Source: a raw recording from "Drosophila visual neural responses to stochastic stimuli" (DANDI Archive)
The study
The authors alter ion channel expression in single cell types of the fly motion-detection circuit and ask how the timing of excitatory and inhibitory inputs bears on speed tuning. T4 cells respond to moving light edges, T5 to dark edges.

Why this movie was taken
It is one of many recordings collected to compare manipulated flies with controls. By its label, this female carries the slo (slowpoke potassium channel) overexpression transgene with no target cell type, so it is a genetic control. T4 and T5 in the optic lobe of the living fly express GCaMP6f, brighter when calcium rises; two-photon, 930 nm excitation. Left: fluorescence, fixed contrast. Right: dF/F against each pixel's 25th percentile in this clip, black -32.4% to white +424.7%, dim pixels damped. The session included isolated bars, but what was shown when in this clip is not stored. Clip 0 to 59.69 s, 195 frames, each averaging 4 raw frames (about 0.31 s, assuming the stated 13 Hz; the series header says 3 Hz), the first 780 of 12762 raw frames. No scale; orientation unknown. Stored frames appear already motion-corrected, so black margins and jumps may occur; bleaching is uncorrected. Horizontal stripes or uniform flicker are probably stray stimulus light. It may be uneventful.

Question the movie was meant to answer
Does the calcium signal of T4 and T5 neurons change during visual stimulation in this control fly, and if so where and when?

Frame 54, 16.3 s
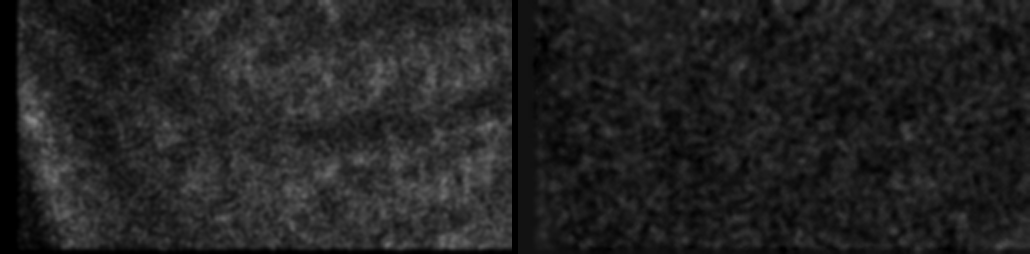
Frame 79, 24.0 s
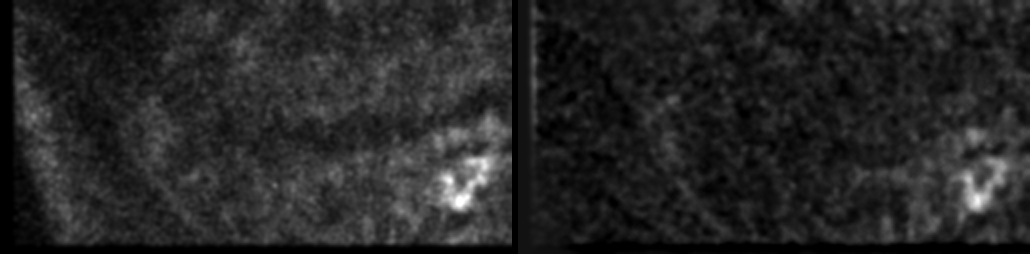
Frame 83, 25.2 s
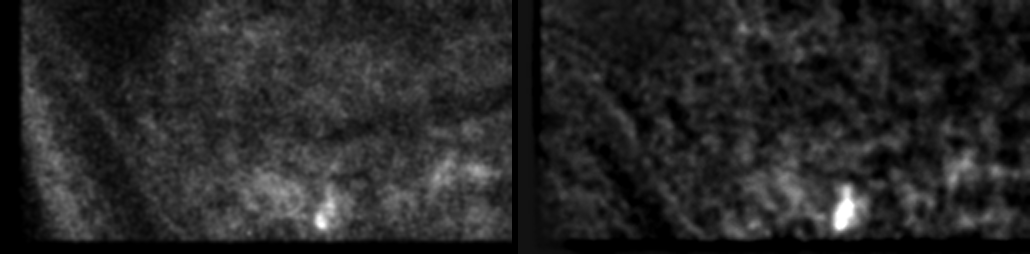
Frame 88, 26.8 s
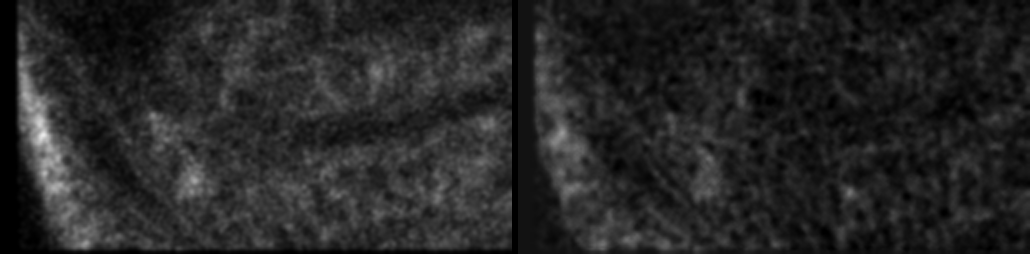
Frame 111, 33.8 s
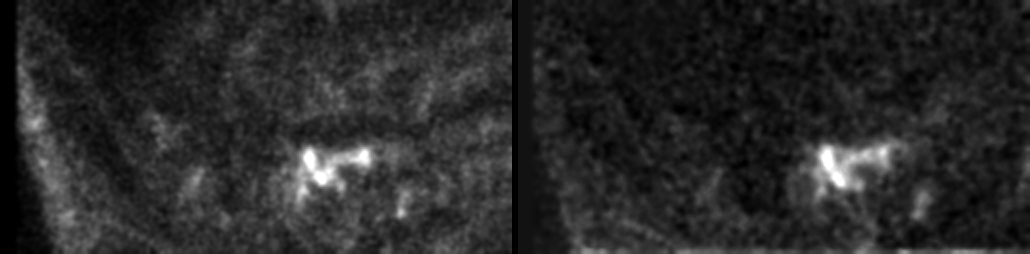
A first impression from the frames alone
Slow GCaMP6f level of the band and gap spot seems to follow screen state: higher when dark, lower when bright. Seen: the spot and band are faint or blurred at 15.1-20.3 s and 39.1-44.3 s, when the background is high. They are bright at 26.8-30.5 s, and the spot is distinct again at 47.7-56.0 s, when the background is low. In both bright epochs the dF/F beside the gap also looks slightly darker than its surroundings (18.5, 20.3, 40.9, 42.5 s). The notes blamed focus drift, but the level alternates, whereas the edge artefact beside the band mostly grows late in the clip. Stray light should raise raw signal, not dim these structures, although added offset does compress dF/F. Inference: tonic calcium in some T4/T5 processes, or in one input region, may depend on luminance. If the band is T4 dendrites, higher calcium in darkness would be unexpected, since other work describes OFF-type glutamatergic input inhibiting T4 in the dark. Stimulus-locked brain movement is the main rival.

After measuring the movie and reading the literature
Some motion-cell calcium is higher in dim periods
In one control fly, signal in part of the motion-detecting T4/T5 cells was higher in all three dim-background periods than in both bright ones, after background subtraction, but with only five periods, no stimulus record and weak repetition in other flies, light level is not shown to be the cause.

Three things could not be tested: what was on the screen, whether a calcium-insensitive marker would do the same, and whether the pattern lasts beyond the 6% of the recording shown. With five epochs, the observed order arises by chance about once in ten.

The observation itself holds in this fly. After subtracting an unlabelled area, the spot reads 312, 196, 678, 175 and 455 over dark, bright, dark, bright and dark epochs; the band 318, 256, 642, 242 and 392; a second spot follows; control neuropil stays at 198-213. The order survives a different background and no subtraction, though the band's first difference is then only 374 against 363. In a tile census 72 of 406 tiles are higher in every dark epoch, all in the left part, and none the reverse. Without subtraction just 5 pass.

Could the processing have made it? Averaging four frames and 1 px smoothing cannot create alternation over tens of seconds. The percentile baseline is not involved, since I used the fluorescence panel. Display conversion leaves control tissue flat. Motion correction left filled margins that spoil the upper band in the last epoch. A single plane cannot exclude a small tilt in depth, and the excerpt holds only about two and a half cycles.

The best reading, at about 0.55, is that part of the T4/T5 population in this fly has slow calcium changes tied to the stimulus, up after darkening and down after a light edge. The cause is inferred. The background follows the same bright and dark order in all five other movies, which suggests screen light. Against a simple luminance level, dark epochs differ twofold, the middle one is a hump, and it follows a movement at 25 s. Left tissue then sits 0.7 px off before registration, and movement, focus and margin terms alone explain 26-42% of the signal, against 47-79% for background. The circular-shift test is not specific, because control tissue passes too.

Replication is poor: one of five flies at best. That fly has 81 of 325 tiles after subtraction but 3 without; the others have 5, 4, 0 and 0, one with as many of opposite sign. The two zeros were in badly registered, dim movies.

The nearest opened paper, PMC8371135, reports sustained OFF responses and light-driven calcium decrements in Tm9, T5's main input, but no significant T5 decrement. PMC8891015 reports tonic glutamatergic inhibition of T4 in darkness. What remains new is a possible dark-high level in T4/T5 themselves, in one fly. The source paper could not be opened; the record is silent.

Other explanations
1) Left-sided movement or focus change, about 0.2. For: about 7 px movement with loss of focus index at 25.2-26.5 s precedes D2; another event at 44.9 s precedes the D3 rise; unregistered left-top tissue sits 0.7 px off in D2 (right -0.2); texture in the spot region correlates less between B and D2 (0.62-0.66) than split-halves (0.81-0.96), though contrast change also lowers it. Against: D1 to B1 and D2 to B2 falls have no such event; fibre area correlates 0.75-0.89 between epochs.
2) Stray-light offset or dF/F compression, about 0.03 for the spots (unsubtracted order also holds); the band's D1-B1 difference does depend on subtraction.
3) Slow decay or rebound after edge responses rather than a light level, about 0.4 as a contributor, overlapping the best explanation. For: decay after light-edge peaks, D2 hump. Against: bright levels end below the D1 level; D3 stays up for about 8 s.
4) Arousal or other state change setting the size of D2, about 0.25; untested.
5) Unrecorded stimulus elements, about 0.15; untestable here.
6) Coincidence of slow drift with 5 epochs, about 0.1 (1 in 10 ordering).

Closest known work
Nearest: PMC8371135, passages opened. Same: Tm9, T5's most numerous input, has sustained OFF responses, receives luminance-sensitive L3 and shows calcium decrements to ON. Differs: that is Tm9; it reports no significant negative T5 calcium response to ON bars even on a dark background. Left as new: only a possible slow dark-high level in T4/T5 GCaMP itself, in one fly.
PMC8891015, passages opened: Mi9 active in darkness; glutamate via GluClα clamps T4 in the dark; voltage; opposite sign if the band is T4 dendrite.
PMC6845231, passages opened: T4/T5 GCaMP6f terminals hardly respond to full-field flashes; a caution against a luminance response, but flashes differ from slow edges.
PMC13211874, passages opened: moving edges used to find T4/T5 regions; C2/C3 suppress T4 ON flash responses.
PMC6917495, passages opened: T5 depolarization and persistent hyperpolarization, voltage.
PMC8967382, not opened (search result): luminance and contrast in first-order interneurons.

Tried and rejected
Offset as the cause in the spots (rejected). Whole-frame shift and focus index as sole cause (weaker predictors than background but not nil). Circular-shift test (not specific: control also passes). Replication as a general rule (fails: 5, 4, 0 and 0 of 325 tiles in four of five movies, and 5 of 325 opposite in one). My earlier count of partial repeats in two more flies rested on hand-drawn regions and is withdrawn. Subtracting control neuropil instead leaves the order unchanged but drives some levels to zero or below, so it is not used for sizes. Source paper not readable.

